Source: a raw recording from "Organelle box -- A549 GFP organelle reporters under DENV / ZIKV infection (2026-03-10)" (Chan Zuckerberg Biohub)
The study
Live A549 human lung adenocarcinoma cells, each well carrying one GFP-tagged organelle marker (NPM1, H2BC21, ACTB, SLC3A2 or G3BP1), were imaged in 3D every 6 h on a spinning-disk confocal, in two uninfected wells, a Dengue-infected well and a Zika-infected well.

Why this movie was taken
It is one of 16 fields of well D4 (Zika, SLC3A2), part of a systematic collection and not chosen for what it shows. Left panel: GFP-tagged SLC3A2, a plasma membrane marker, as a maximum projection that may not span the cells' whole depth, at gamma 0.7; the brightest parts can saturate. Right panel: the same field in label-free phase, reconstructed from brightfield, one plane. 0.353 µm per pixel. Four frames, at 0, 6, 12 and 18 h after the first; filming began a few hours after virus was added, exact delay and dose not given. No channel reports which cells are infected. Cells can move, divide or detach unseen between frames. Bleaching, drift and focus are uncorrected. Dengue and uninfected movies share the layout and fixed contrast; fields of one well may overlap and are not independent replicates.

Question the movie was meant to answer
In a well given Zika virus, do cell shape, cell number and the SLC3A2 signal change over 18 h, and does any change differ from uninfected or Dengue wells?

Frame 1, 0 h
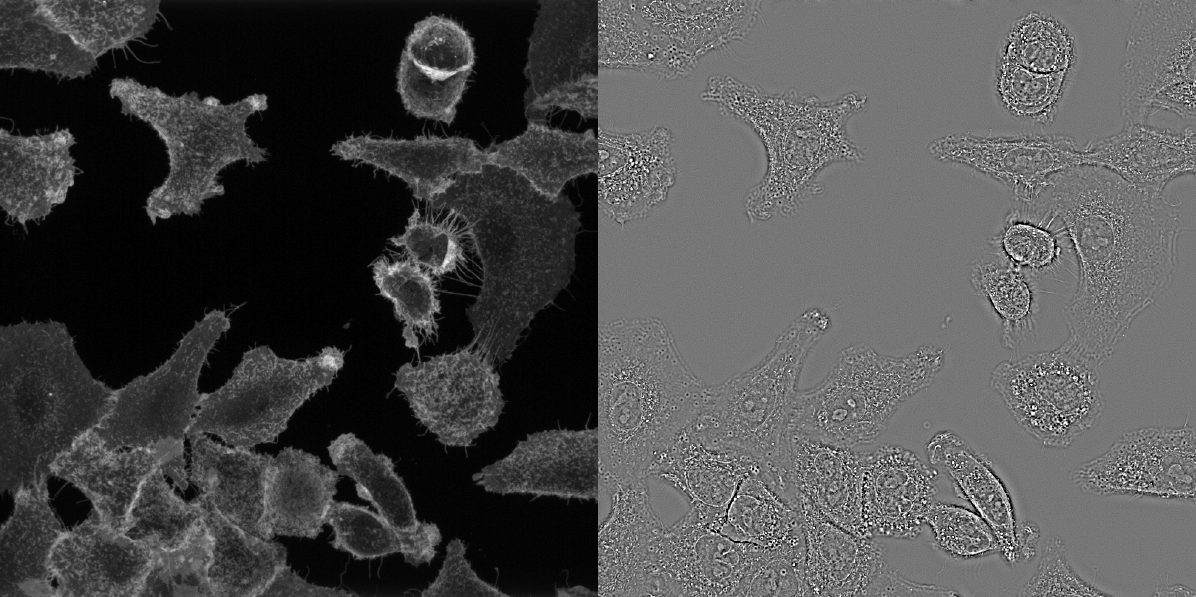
These A549 cells, a lung epithelial tumour line, carry GFP-tagged SLC3A2 (CD98 heavy chain), the membrane glycoprotein that brings amino acid transporters such as LAT1 to the surface and also binds β1 integrins, linking nutrient uptake to adhesion. Its signal here outlines the plasma membrane. Zika is known to enter such cells by endocytosis and replicate on remodelled ER, with overt damage usually following a day or more later. The experiment asks whether infection alters shape, number or surface SLC3A2 over 18 h.

For now the population looks adherent and proliferative. Cells form a loose cluster with open substrate around it, and many are spread or polarised, with SLC3A2 in short dorsal microvilli or ridges, fine edge protrusions and bright protruding tips. A rounded pair shares a bright membrane interface, which suggests recently divided daughters. Two small compact cells are tethered by long thin fibres to the substrate and toward a broad neighbour; they are probably also post-mitotic, though retraction from stress would look similar. Very flat cells appear dimmer, at least partly because thicker, folded or edge-on membrane stacks more signal into the projection, so brightness is not simply expression. Nothing here identifies infected cells, and rounding alone cannot be attributed to Zika.

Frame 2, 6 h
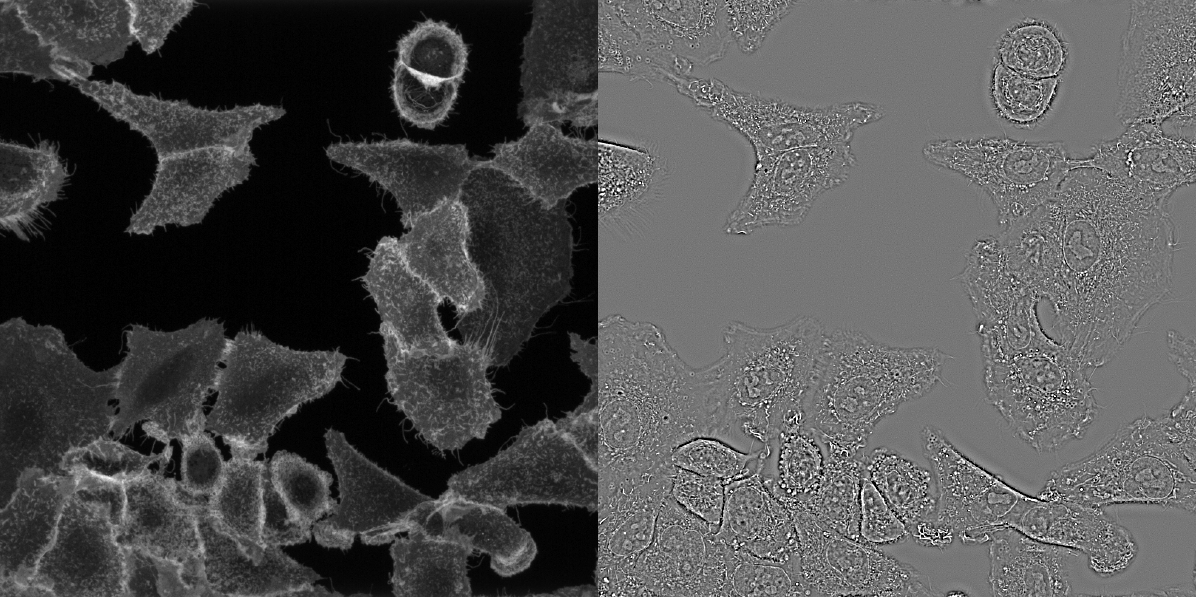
The cells are still dividing, spreading and making contacts, with no obvious sign of virus damage yet. The two small tethered cells have flattened and joined each other and the rounded neighbour below, which favours post-mitotic respreading over stress retraction. That neighbour has also spread, and its dense SLC3A2-marked microvilli have become sparser ridges, probably because folded membrane is drawn out to cover a larger area. The isolated multi-armed cell is now two nucleated cells sharing a thin SLC3A2-lined border, so it most likely divided unseen.

The upper rounded pair has not flattened. Daughters usually respread within a few hours, so recent division alone no longer explains it well; weak adhesion or one cell partly enclosing the other is possible.

Several cells in the crowded cluster are now compact, and a cell at the left edge has thickened and trails fibres, suggesting mitotic rounding or retraction. SLC3A2 remains mostly at the surface, and nothing here can be assigned to Zika.

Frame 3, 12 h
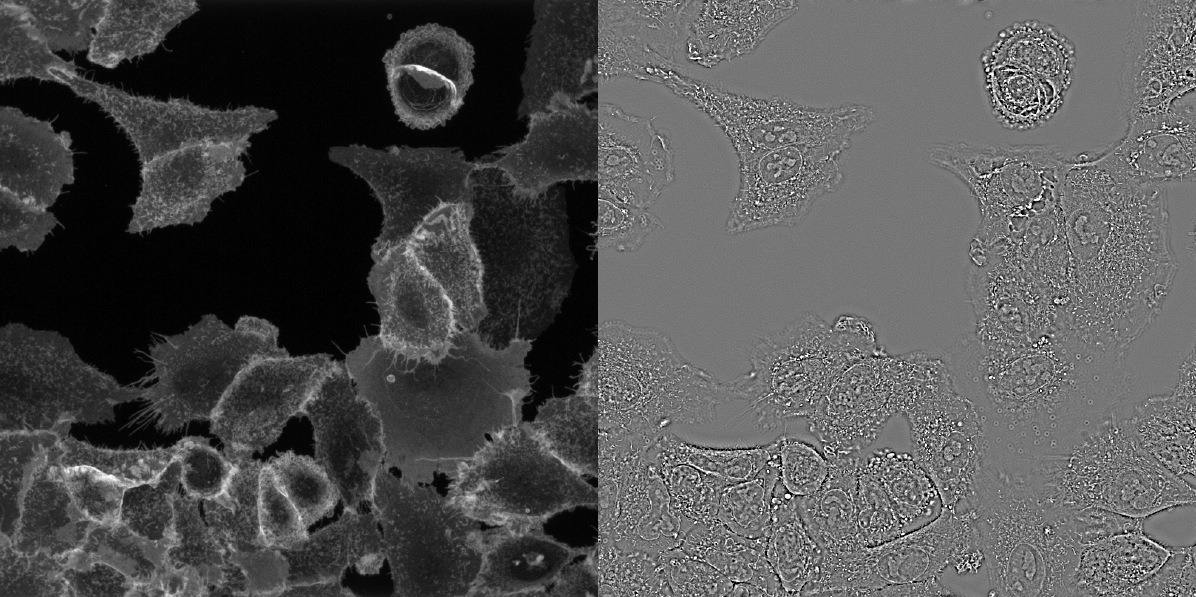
The cells keep dividing and filling open substrate, and the lowest cell of the central chain has probably become the broad, smooth sheet joining chain to cluster. Its nucleus lies where it was, with granules gathered around it and a nearly featureless periphery. If it is one cell, its outline has more than doubled, from about 940 to 2,150 µm², while SLC3A2 per area across its smooth interior fell by roughly a third and the ridges vanished. Cells are known to draw on folded membrane as they spread (PMC3728925), so its folds were probably pulled into a thin lamella, perhaps with new membrane added. Oncotic swelling or weakened cortical actin could also smooth it, though edge filopodia fit spreading better. A neighbour's protrusions appear to lie across it.

At the left edge the thickened cell is replaced by two nucleated cells with an SLC3A2-lined border, so mitotic rounding now best explains its earlier shape. Their surfaces have already begun to smooth, with sparse ridges left near the nuclei.

The upper rounded pair has exchanged fine surface fibres for rounded blebs about 2 µm across. Its interface now curves around the lower cell, whose contents have drawn in and left clear gaps. This looks like cortical stress, early death or one cell capping the other, with entosis possible. Single cells cannot show whether Zika contributes, and there is no widespread cell loss.

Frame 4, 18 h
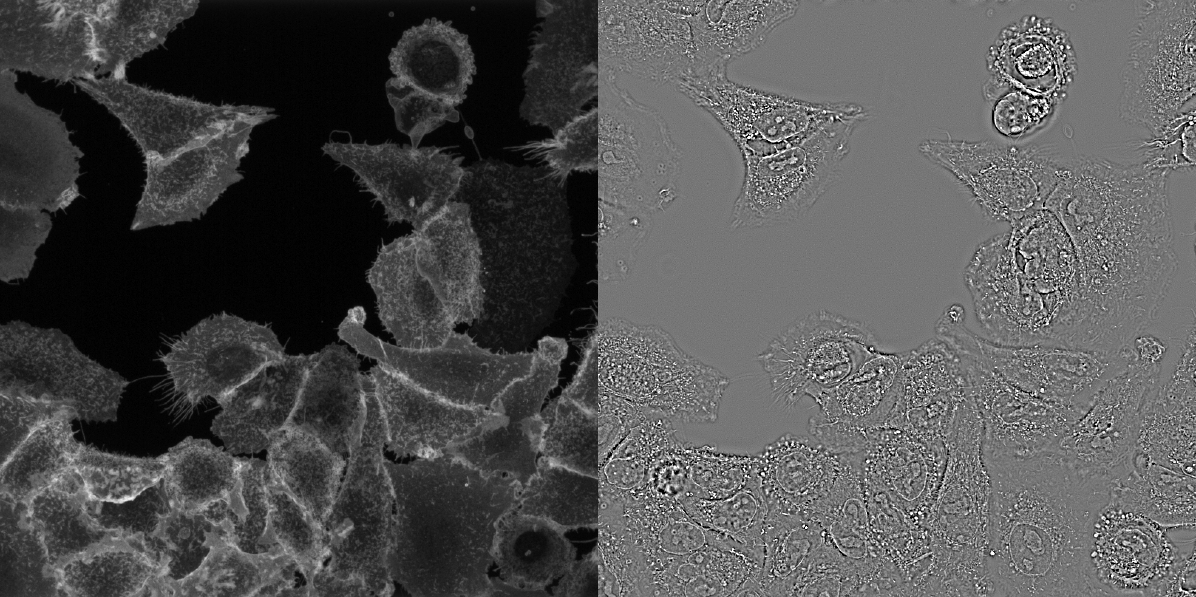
The broad smooth sheet has given way to several smaller cells, and their nuclei and SLC3A2-rich borders lie where it was. It probably divided unseen and its daughters respread, although at least three cells share the space, so neighbours probably moved in too. Short ridges reappear here; if some of these are its daughters, the smooth state was reversible, which weakens oncotic swelling as an explanation. Two lobes end in rounded, folded tips, probably retracting edges. The left-edge pair has lost nearly all its remaining ridges while spreading.

The broad flat cell beside the chain is about half as bright in SLC3A2 as at 6 h, while the average over cell-covered area is nearly unchanged. Its fine ridges stay sharp, so neither lost focus nor uniform bleaching explains it well; lower surface SLC3A2 in this cell is a candidate.

The upper rounded pair has changed most. The bright interface is gone, and a bleb-covered cell with a compact granular body inside a clear space sits against a dimmer, lobed, vacuolated partner with thin tethers. This could be an engulfed cell in a vacuole or a shrunken dying cell, and SLC3A2 does not outline the inner body, so engulfment is neither shown nor excluded.

At lower right a compact cell has rounded and gained surface blebs; a nuclear outline still seems visible, favouring stress or retraction over mitosis. The population stays adherent, its covered area no longer growing, and nothing here identifies a Zika effect.

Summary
SLC3A2 partners with amino acid transporters and β1 integrins, so the GFP tag marks a membrane involved in both nutrient uptake and adhesion. At 0 h the A549 cells were mostly adherent, with SLC3A2 on ridges, edge protrusions and contacts. By 6 h the small tethered cells had respread, and the isolated multi-armed cell had become a bordered pair, most likely by unseen division. By 12 h the thickened left-edge cell was also replaced by a pair, and a broad, smooth cell bridged the central chain and lower cluster. By 18 h several smaller cells occupied that bridge, through division, migration or both, while the lower cluster was crowded and the upper gap stayed open. The upper rounded pair never spread; it blebbed and its contents drew in at 12 h, and by 18 h it looked like dying or cell-in-cell material. One flat cell lost about half its SLC3A2 signal between 6 and 18 h. Otherwise membrane folding and spreading changed cell by cell, with SLC3A2 mainly at surfaces. Infection status remained unknown throughout.

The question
The movie answers this partly. Shape changes in both directions: most cells spread, while a few round or bleb. Nuclei rise from roughly 30 to roughly 40 by eye, including cells crossing the field edges. Cell-covered area goes 52, 60, 66 and 66% of the field, so growth stops showing after 12 h. Mean SLC3A2 signal over that area stays within about 4%, so there is no field-wide gain or loss, and no widespread cytopathic effect by 18 h; in other work A549 apoptosis was seen 48 h after high-dose Zika infection (PMC7349056).

Comparison with a few other fields gives a lead, not an answer. From 12 to 18 h, cover was also flat in a second Zika field, rose 3 points in a Dengue field and rose 6 to 11 points in three uninfected fields. Mean SLC3A2 fell 2 and 7% in the Zika fields and 12% in the Dengue field, but rose 0 to 3% in the uninfected ones. Fields differ in starting density, each virus has one well, and cells cross the edges, so this cannot be assigned to infection. Compact tethered pairs, folded tips and bleb-studded cells also occur in uninfected wells.

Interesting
1. The upper pair stays rounded for 18 h, blebs from 12 h, and ends with a compact body inside a clear space. A bleb-studded rounded pair also occurs in the Dengue field. This could be failed adhesion, early death or entosis, in which most internalised cells die (PMC5505699). Persistent non-spreading is clear; the cause is uncertain. Frequent 3D imaging with death, lysosome and viral-antigen markers would help separate these.

2. Surface ridges disappear from the bridging cell at 12 h, as its outline more than doubles, and fade in the left-edge pair through 12 and 18 h. Smoothing therefore probably follows spreading rather than division. Confidence is moderate. Actin and membrane-tension probes, with tracking every few minutes, would test this.

3. The flat cell beside the chain dims by half while its ridges stay sharp and the field average holds. It may have withdrawn or stopped replacing surface SLC3A2, although thinning or height within the projection could contribute. It is a single cell. Surface antibody labelling with a viral-antigen stain, compared with flat cells in uninfected wells, would test it.

